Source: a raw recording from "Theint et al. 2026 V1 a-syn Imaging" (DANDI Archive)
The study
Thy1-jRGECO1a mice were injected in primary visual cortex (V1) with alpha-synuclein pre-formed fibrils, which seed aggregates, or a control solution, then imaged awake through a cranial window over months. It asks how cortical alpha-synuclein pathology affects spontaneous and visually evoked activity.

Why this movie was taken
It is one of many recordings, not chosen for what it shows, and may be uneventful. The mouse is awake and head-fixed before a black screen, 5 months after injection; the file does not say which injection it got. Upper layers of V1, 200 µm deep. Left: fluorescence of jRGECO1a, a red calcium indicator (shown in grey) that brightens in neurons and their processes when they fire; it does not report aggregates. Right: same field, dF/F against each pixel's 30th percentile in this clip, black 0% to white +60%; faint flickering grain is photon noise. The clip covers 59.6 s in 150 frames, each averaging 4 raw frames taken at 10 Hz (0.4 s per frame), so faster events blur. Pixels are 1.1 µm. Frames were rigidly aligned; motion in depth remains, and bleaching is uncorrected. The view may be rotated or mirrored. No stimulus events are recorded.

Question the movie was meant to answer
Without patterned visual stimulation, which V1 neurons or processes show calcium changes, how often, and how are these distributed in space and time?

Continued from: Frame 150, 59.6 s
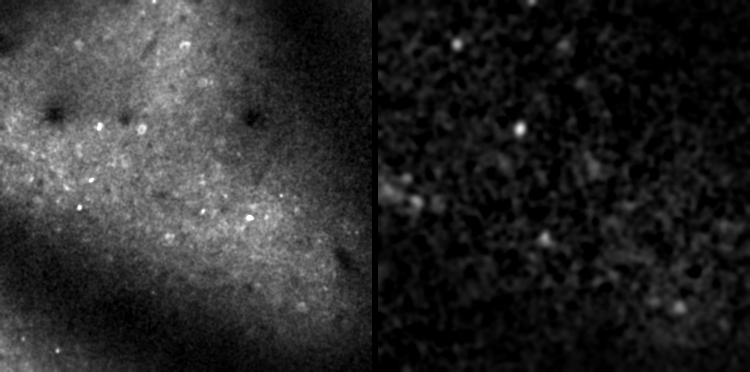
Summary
Upper-layer V1 pyramidal neurons, probably with dendrites of deeper cells among them, mostly rest near baseline. When synaptic input drives spikes, calcium enters and jRGECO1a brightens; pumps and buffers then clear it, usually within a frame or two. Here about five neurons or processes were detectably active in a typical 0.4 s frame, and the active set kept changing.

Looser groups formed at 1.6–2.4 s, around 8.4–8.8 s and at 12.4 s. Two elements about 70 µm apart kept returning. The central profile fired at 7.6–8.4 s, with interruptions from 9.6 to about 16 s, then at 20.4, 33.2–34.4, 37.6–38.0 and 43.2–43.6 s. The well-lit-band profile below it fired at least ten times, including 12.4–16.4, 22.0, 26.8–28.8, 32.8–36.0, 44.8 and 54.8–56.0 s. A very strong upper-tissue event at 54.4–55.6 s was gone by 56.0 s, and a ring-shaped probable soma lit up at 59.2–59.6 s.

Neuropil brightness rose and fell by several per cent, usually for under a second. In the abrupt drops at 11.2 s (about 12%) and 36.8 s, steady puncta did not dim and fixed structure stayed put; at 52.4 s no clear depth shift appeared either. Brief losses of shared input therefore fit better than lost detection or depth shift, though the input itself is not recorded. Movement is clear at 5.6 s.

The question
The movie answers this in large part. At a cut of six times local noise, about 210 compact sites across roughly 0.15 mm² showed about 450 calcium episodes in 59.6 s, some two per active site per minute. About two thirds filled a single 0.4 s frame. Just over half the sites were active once; the rest recurred, about 20 of them five times or more. Stricter cuts lower the counts but still leave about 40% of sites recurring.

Active sites are spread over the upper tissue and well-lit band (2.0, 13.2, 54.8 and 59.6 s). The scarcity in vessel shadow probably reflects poor detection. In the first 13 s sites fired together more than independent timing predicts; after that, their overlap was no more than chance. No convincing network-wide burst appeared.

Most profiles cannot be assigned to soma, dendrite or axon, one cell may contribute several sites, and movement early in the clip may add some. Without the injection identity or a comparison, the movie cannot show whether pathology changed activity.

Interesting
1. Several compact profiles stay very bright with little dF/F (0.0 to 59.6 s). They are about 4–7 µm wide, smaller than most active profiles (about 7–11 µm). Lysosomal jRGECO1a, known to be non-responsive in mouse V1 [PMC4846379], is the likeliest cause, but high expression or sustained calcium remains possible. Staining the same tissue for LAMP1 and phosphorylated alpha-synuclein, or imaging calcium lifetime, would help separate these.

2. A few elements account for much of the recurrence. The central profile and the one below it each fired in many episodes, yet their time courses were nearly unrelated while both were active at 9.6–16.8 s. They could be unusually excitable cells or ones receiving sustained input. I am confident of the recurrence, not of the cause. Tracking them across sessions with pupil and running measurements, and targeted patch recording, would test this.

3. Neuropil and compact profiles are only loosely coupled: the number of active sites rises moderately with neuropil brightness (correlation about 0.4), but neuropil rose at 19.6 s with almost no strong events, and the central profile fired at 37.6 s while neuropil was low. Neuropil may largely reflect shared axonal and dendritic input, as its wide coherence in mouse V1 suggests [PMC5519560]. Confidence is moderate. Imaging with a static second-channel marker, plus axon-targeted sensors, would test it.

